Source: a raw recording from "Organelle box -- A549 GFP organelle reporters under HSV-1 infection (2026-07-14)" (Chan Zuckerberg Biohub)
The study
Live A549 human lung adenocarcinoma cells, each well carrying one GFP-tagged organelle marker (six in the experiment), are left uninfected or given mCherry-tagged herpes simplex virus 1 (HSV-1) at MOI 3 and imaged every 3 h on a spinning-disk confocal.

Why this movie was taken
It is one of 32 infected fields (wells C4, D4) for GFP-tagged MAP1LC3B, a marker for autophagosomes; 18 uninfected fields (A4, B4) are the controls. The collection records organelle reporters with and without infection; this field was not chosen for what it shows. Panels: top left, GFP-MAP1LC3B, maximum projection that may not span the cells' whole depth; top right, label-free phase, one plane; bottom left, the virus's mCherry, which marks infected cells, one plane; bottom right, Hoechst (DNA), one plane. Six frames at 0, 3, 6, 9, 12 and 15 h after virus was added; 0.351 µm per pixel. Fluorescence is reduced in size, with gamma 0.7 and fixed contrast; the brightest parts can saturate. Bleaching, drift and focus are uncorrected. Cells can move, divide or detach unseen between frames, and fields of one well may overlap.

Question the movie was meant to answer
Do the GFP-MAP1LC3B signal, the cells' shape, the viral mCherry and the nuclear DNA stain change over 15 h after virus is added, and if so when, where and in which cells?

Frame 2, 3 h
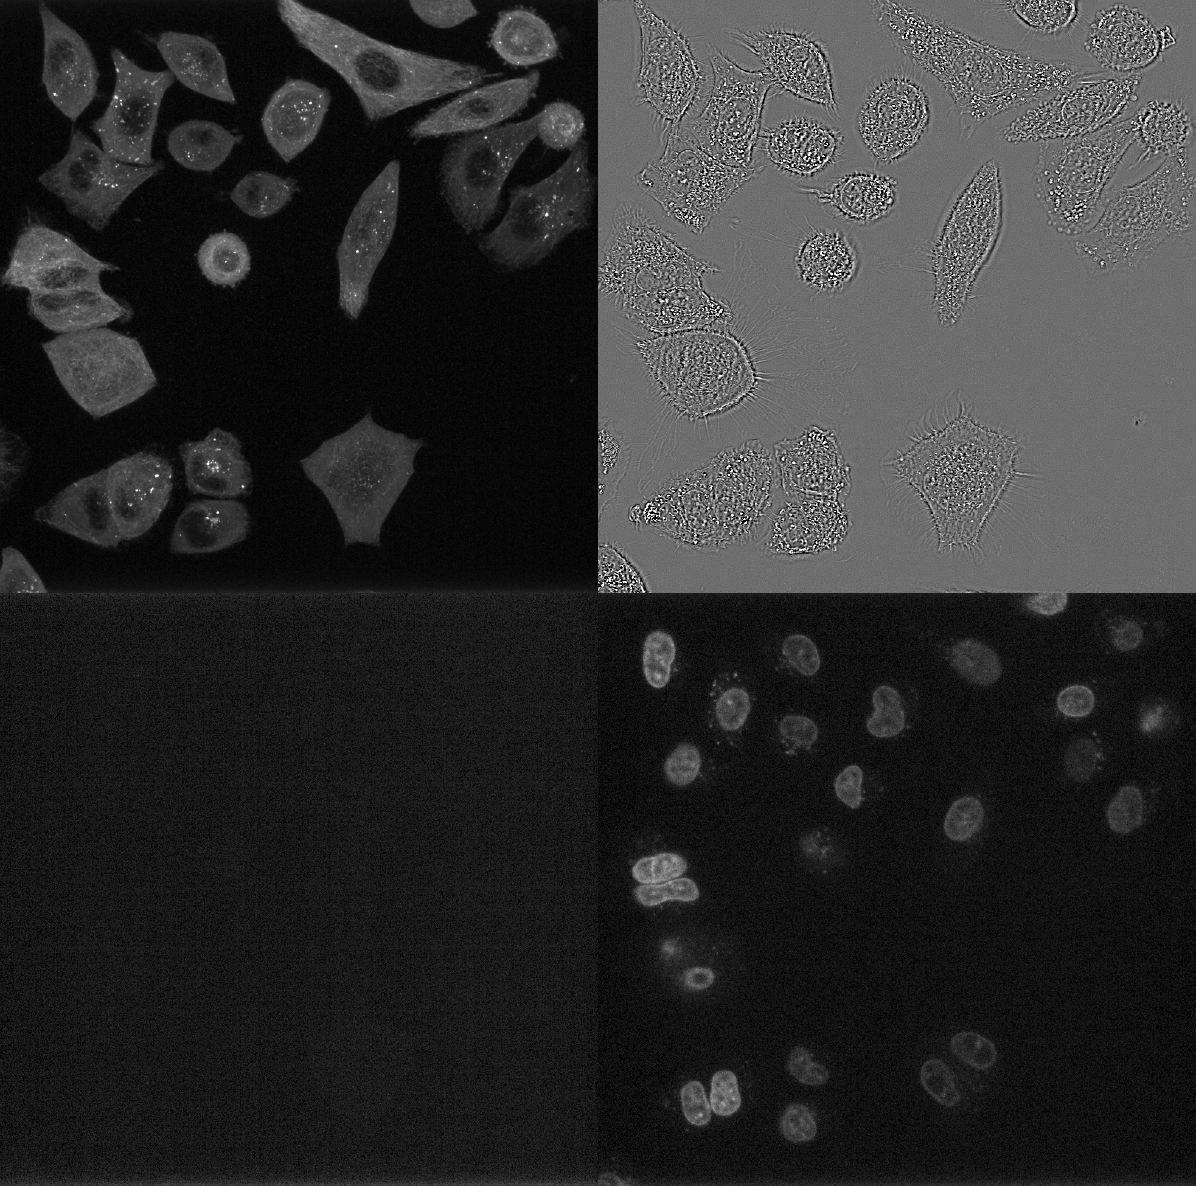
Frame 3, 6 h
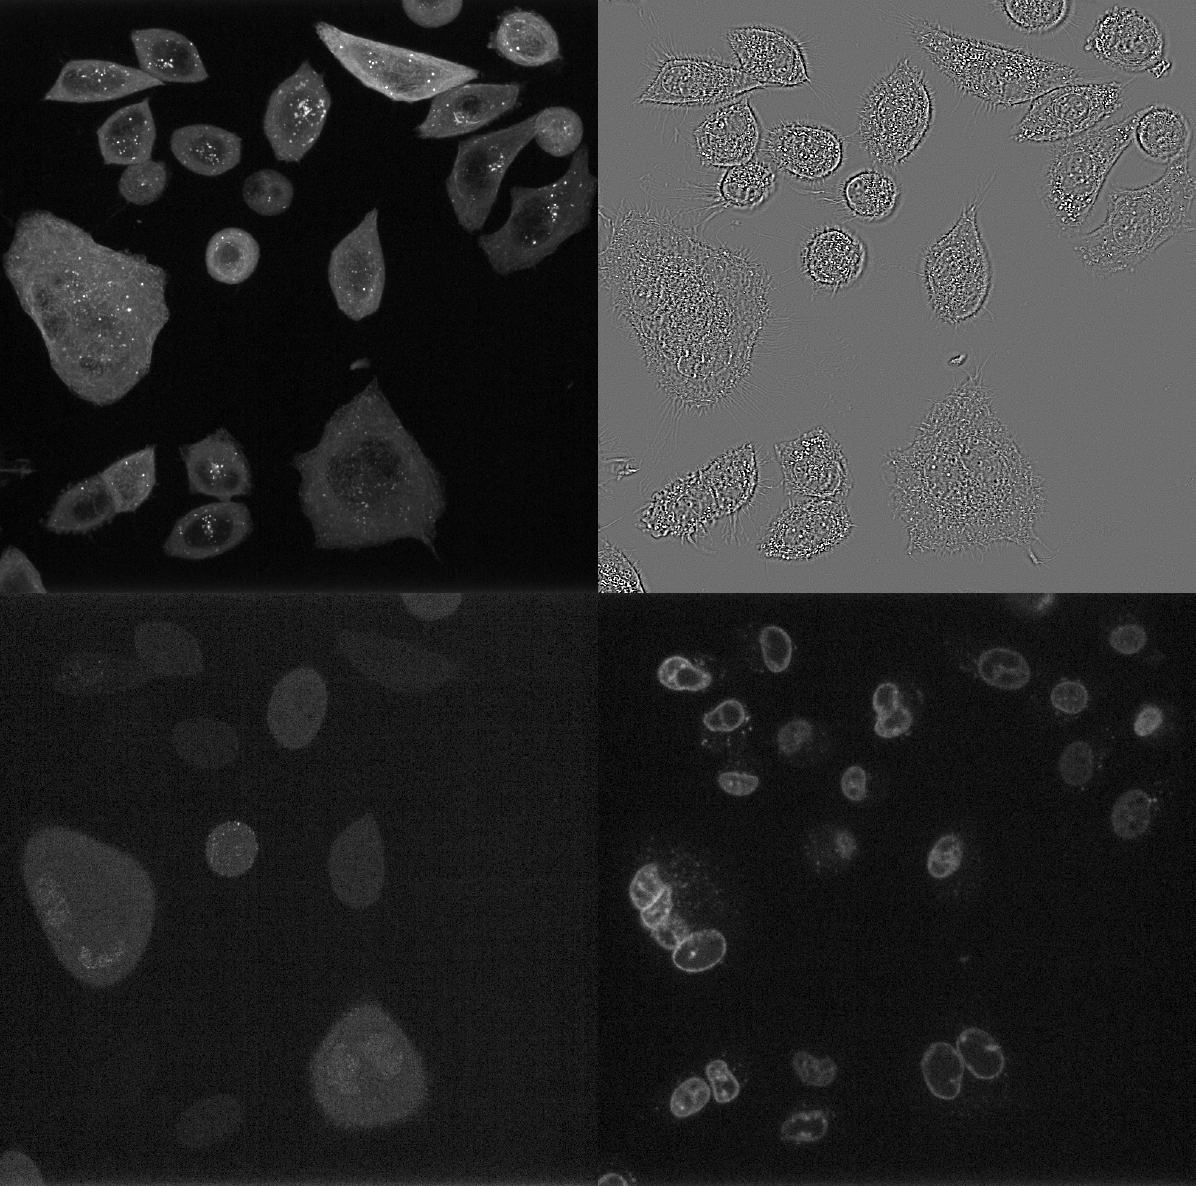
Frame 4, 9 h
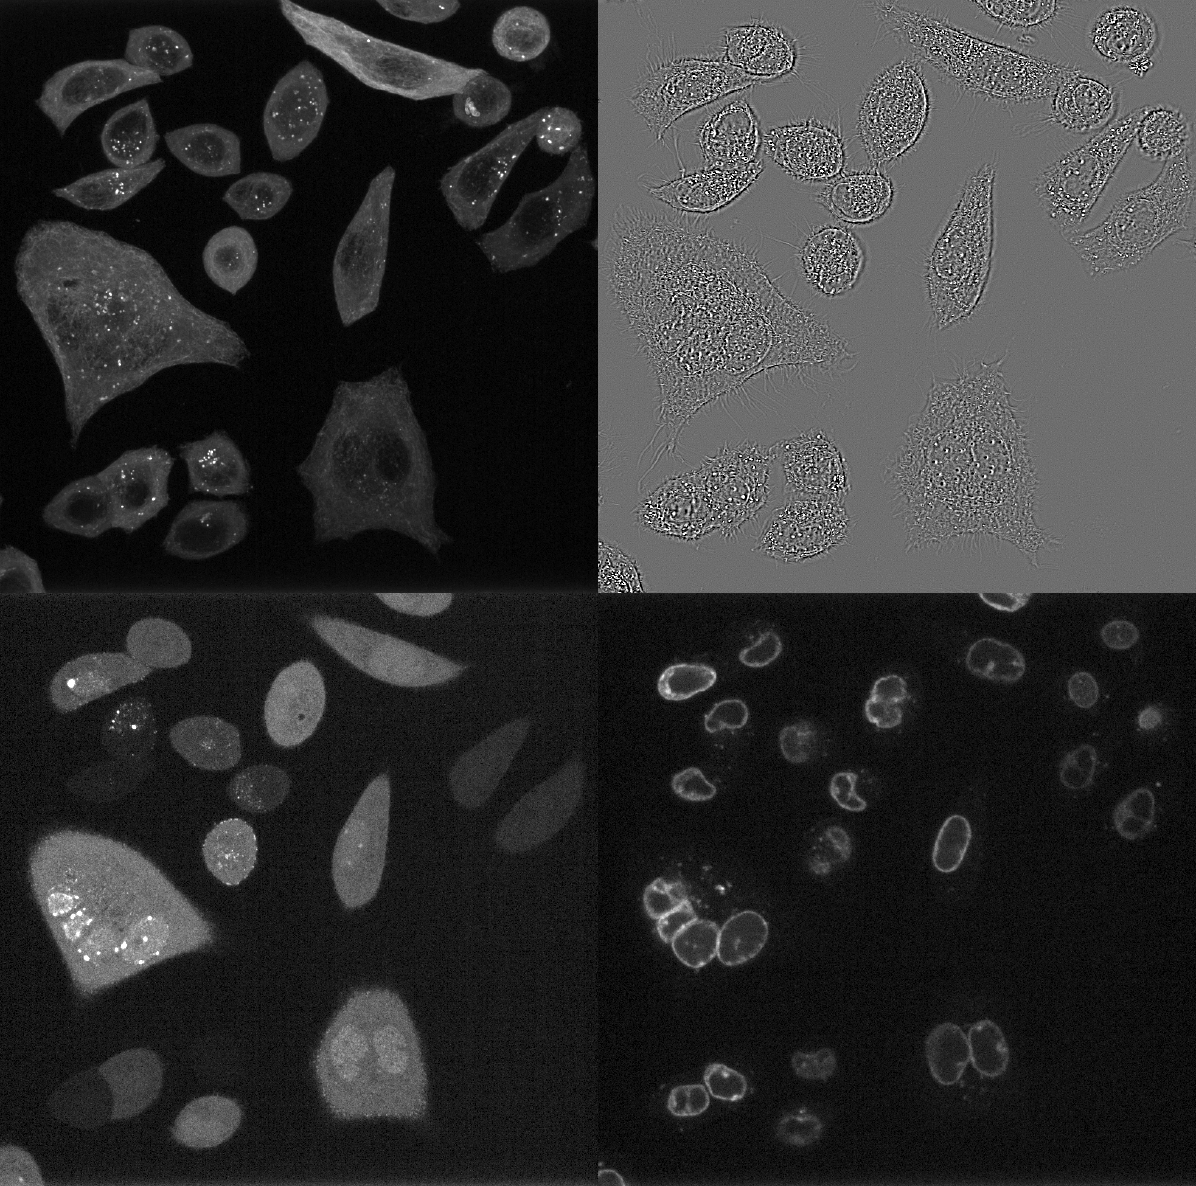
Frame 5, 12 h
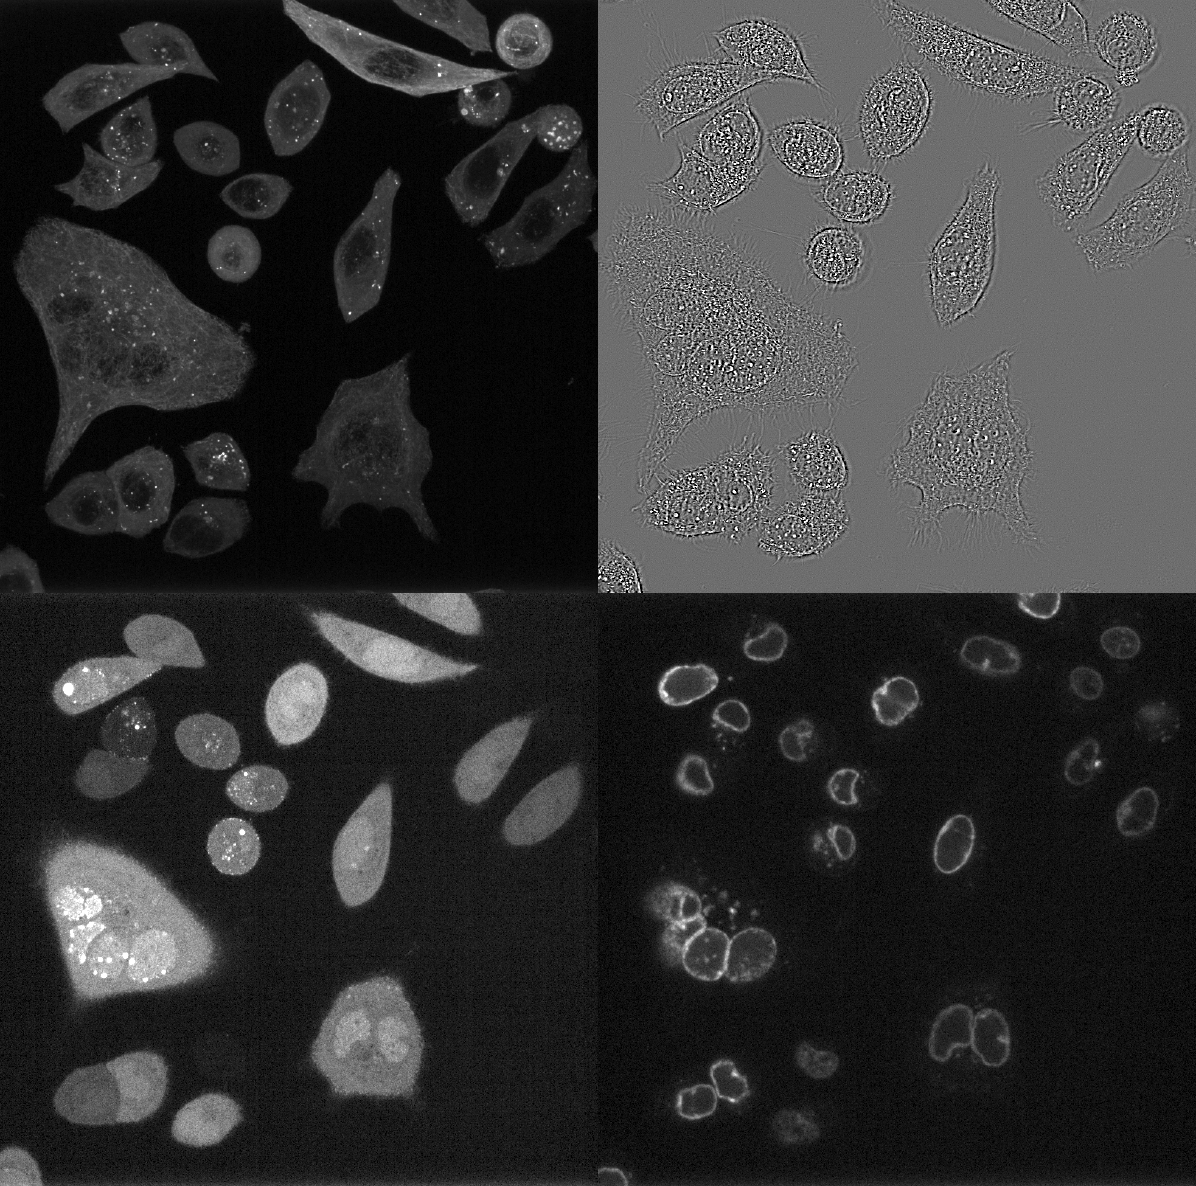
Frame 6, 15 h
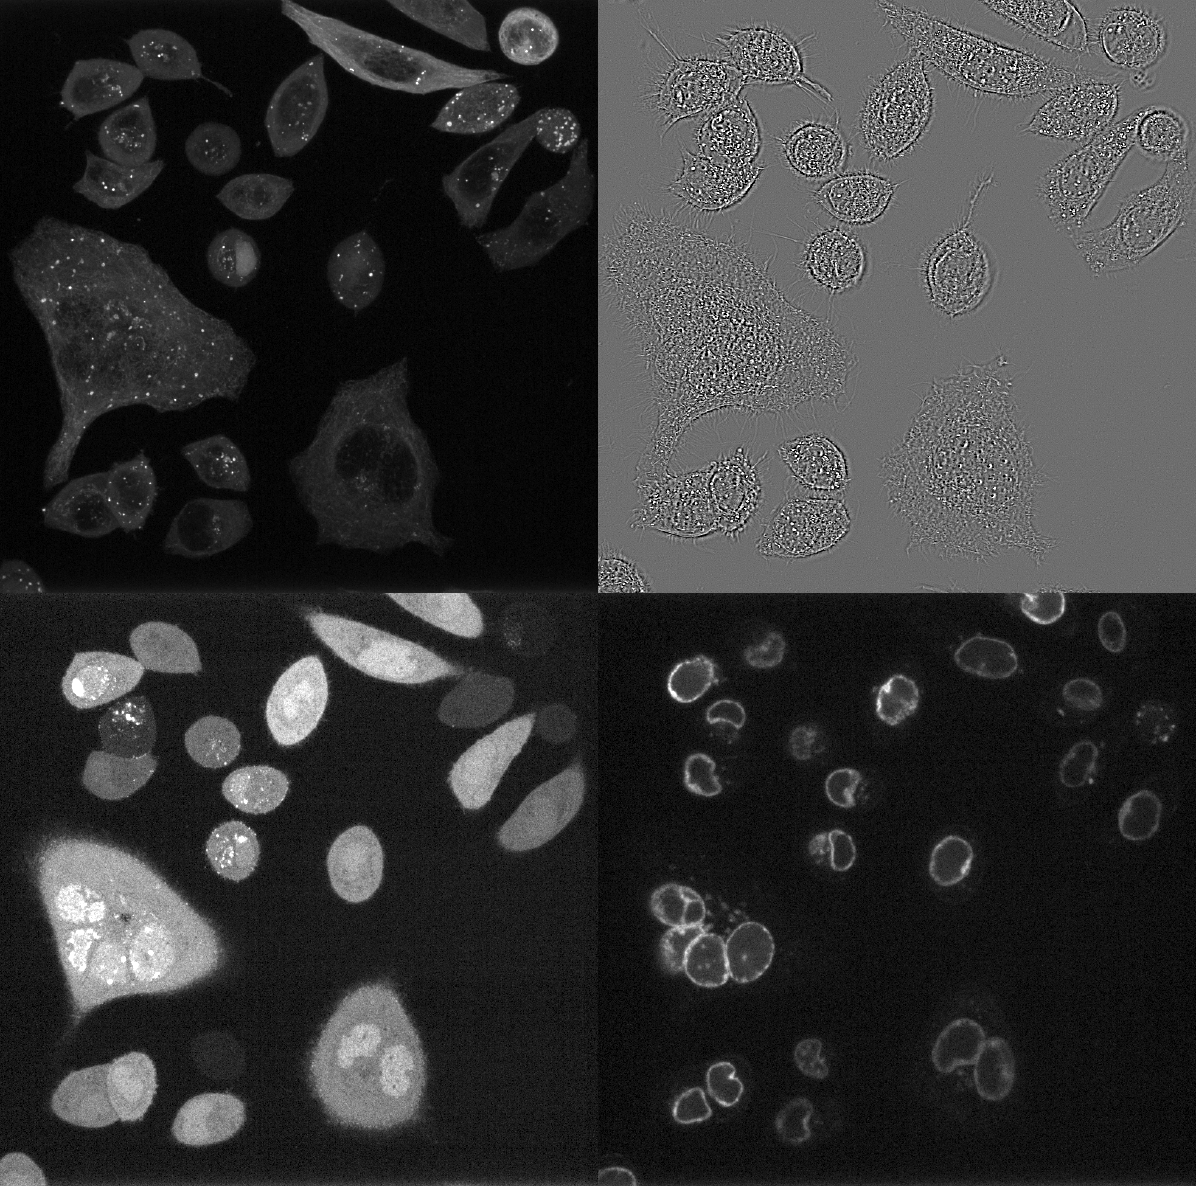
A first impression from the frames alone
Diffuse LC3B moves into a Hoechst-rimmed nucleus within 3 h. Frames: the nuclear region is dark in GFP-MAP1LC3B at 12 h; at 15 h a bright patch lies inside the cell while the cytoplasm has dimmed, and notes place it inside the Hoechst rim. This cell rounded at 3 h, was mCherry-positive at 6 h and has bright viral foci. Knowledge: free LC3 can shuttle between nucleus and cytosol, and late HSV-1 disrupts lamina. Inference: altered nuclear transport, deacetylation-linked retention, binding to a viral compartment, or envelope leakage. A leak should equalise the two pools, so a nucleus brighter than the cytoplasm would suggest retention.

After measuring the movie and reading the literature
LC3B fills a few nuclei late in herpes infection
In six closely checked herpes-infected lung cells, a tagged autophagy protein dimmed in the cytoplasm and became two to three times brighter in the nucleus than outside it within one 3-hour interval, for reasons these movies cannot settle.

What is untested comes first. The movies contain no leak reporter, death dye, transport inhibitor or GFP z-stack, so they show where LC3B signal is, not why. The only leak proxy, viral mCherry, gave no clear answer (p=0.19, n=6).

In control cells GFP-LC3B is mostly cytoplasmic and nuclei look dark. The named infected cell differs at 15 h: a smooth patch fills its Hoechst rim and N/C is about 3, up from 1.1–1.4. Two parts of the first reading fail. The dark area at 12 h lay beside the nucleus, and by the automatic mask the nucleus did not gain signal (505 → 468), although a hand-placed box gives ×1.2. GFP is a maximum projection, which hides a round cell's nucleus under cytoplasm; loss of cytoplasmic signal alone could unmask it. Entry into this particular nucleus is therefore not shown.

Flat cells make the stronger case. Five, across four infected fields in two wells, had dark nuclei at one frame and bright ones at the next (15 or 18 h): nucleus ×1.4–3.2, cytoplasm ×0.33–0.55. They are the top five N/C rises of the late scan. Under one fixed rule, 5 of 226 late mCherry-positive intervals qualify and 0 of 193 control intervals; with the named cell, 6 of 226. The contrast is weak (p=0.065 and 0.033), and intervals and fields are not independent. Infected wells also gave seven looser hits in mCherry-low cells, three late and four early; those viewed were round, edge or blebbing cells. Virus dependence is thus suggested, not established. mCherry level does not predict N/C.

Both cells with a later frame kept the state and their mCherry for 3 h, so they had not lysed. In one binucleate cell, one nucleus reached 2.34 and its neighbour 0.96, which hints at control nucleus by nucleus, from one case.

The best explanation is inferred: cytosolic LC3B is released or the envelope loosens, and the nucleus retains LC3B. Leak alone would stop at equality. Uninfected COS-7 and HeLa nuclei already hold EGFP-LC3 about 1.8-fold over cytoplasm, with slow exchange, and late HSV-1 pore dilation is known. A general dying-cell change remains open.

The nearest study saw no nuclear GFP-LC3 in HSV-1 infection, fixed at 6 h. The late live switch is what is left as new; ten searches found no report of it. The archive's GFP stacks, a free-GFP control and a death dye would be the next tests.

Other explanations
1. General dying- or stressed-cell change: not excluded and not testable here. For, several event cells retract, mCherry-low cells in infected wells also gave scan hits, and control fields are confluent and healthier. Against, two of two followable cells kept mCherry for 3 h. About 25%; it overlaps the favoured mechanism.
2. Pure envelope leak: for, late HSV-1 pore dilation in Vero (PMC6584977). Against, N/C ends well above 1. About 7%.
3. Altered active transport: for, leptomycin B gives nuclear GFP-LC3 in trabecular meshwork cells (PMC13622259). Against, leptomycin B had no effect on EGFP-LC3 in COS-7/HeLa (PMC2843706). About 12%.
4. Viral nuclear binding partner or compartment: nuclear GFP is fairly uniform and not matched to mCherry foci; no compartment marker. About 10%.
5. Selective loss of cytosolic LC3 with a stable nuclear pool: fits the named round cell by mask (nucleus ×0.93); fails for the five flat cells. About 6% as the general cause.
6. Projection or segmentation artefact: the maximum projection hides round-cell nuclei and produced false scan hits. It could manufacture part of the named cell's change, since thinning cytoplasm unmasks the nucleus. In flat cells a thicker cytoplasmic cap could brighten the nuclear area, but should not follow the rim and its cleft (other3). About 4%.
SIRT1 deacetylation is reported to send LC3 out of the nucleus, opposite to the reader's 'deacetylation-linked retention'.

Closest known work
PMC12294389 (opened at search words), nearest: HSV-1 in HOG cells; nuclear LC3B staining is a polyclonal-antibody artefact, and transfected GFP-LC3 gave no nuclear signal. Same: HSV-1 and GFP-LC3B. Differs: fixed at 6 hpi, MOI 40, no time series; our six cells are at 15–18 h and need no antibody. Left as new: a late, single-cell switch seen live.
PMC2843706 (opened at search words): uninfected COS-7/HeLa; diffuse EGFP-LC3 about 1.8-fold nuclear, slow exchange. Differs: steady state, no virus, no abrupt switch.
PMC13622259 (preprint, opened at search words): nuclear GFP-LC3 after leptomycin B or stretch, as vesicles/puncta rather than diffuse filling.
PMC6584977 (opened at search words): late HSV-1 pore dilation and envelope impairment in Vero; no LC3 in the passages read.
PMC7184752 (abstract only): apoptosis makes the envelope leaky.

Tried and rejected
- Simple N/C threshold (>1.3): many false hits from puncta, round and edge cells; replaced by linked changes plus viewing.
- Patch-in-rim overlap did not close the rim and gave no number; replaced by a mask-shift test, all six within 7 px, two of them displaced by 4–6 px.
- Rule without a cytoplasmic-loss condition gave 7 late infected hits; adding it gives 6, of which one is an mCherry-low blebbing cell, not counted.
- mCherry as leak reporter: inconclusive, n=6.
- Controls show small one-step nuclear rises, ending at N/C about 1.1 or less among those listed; not filling.

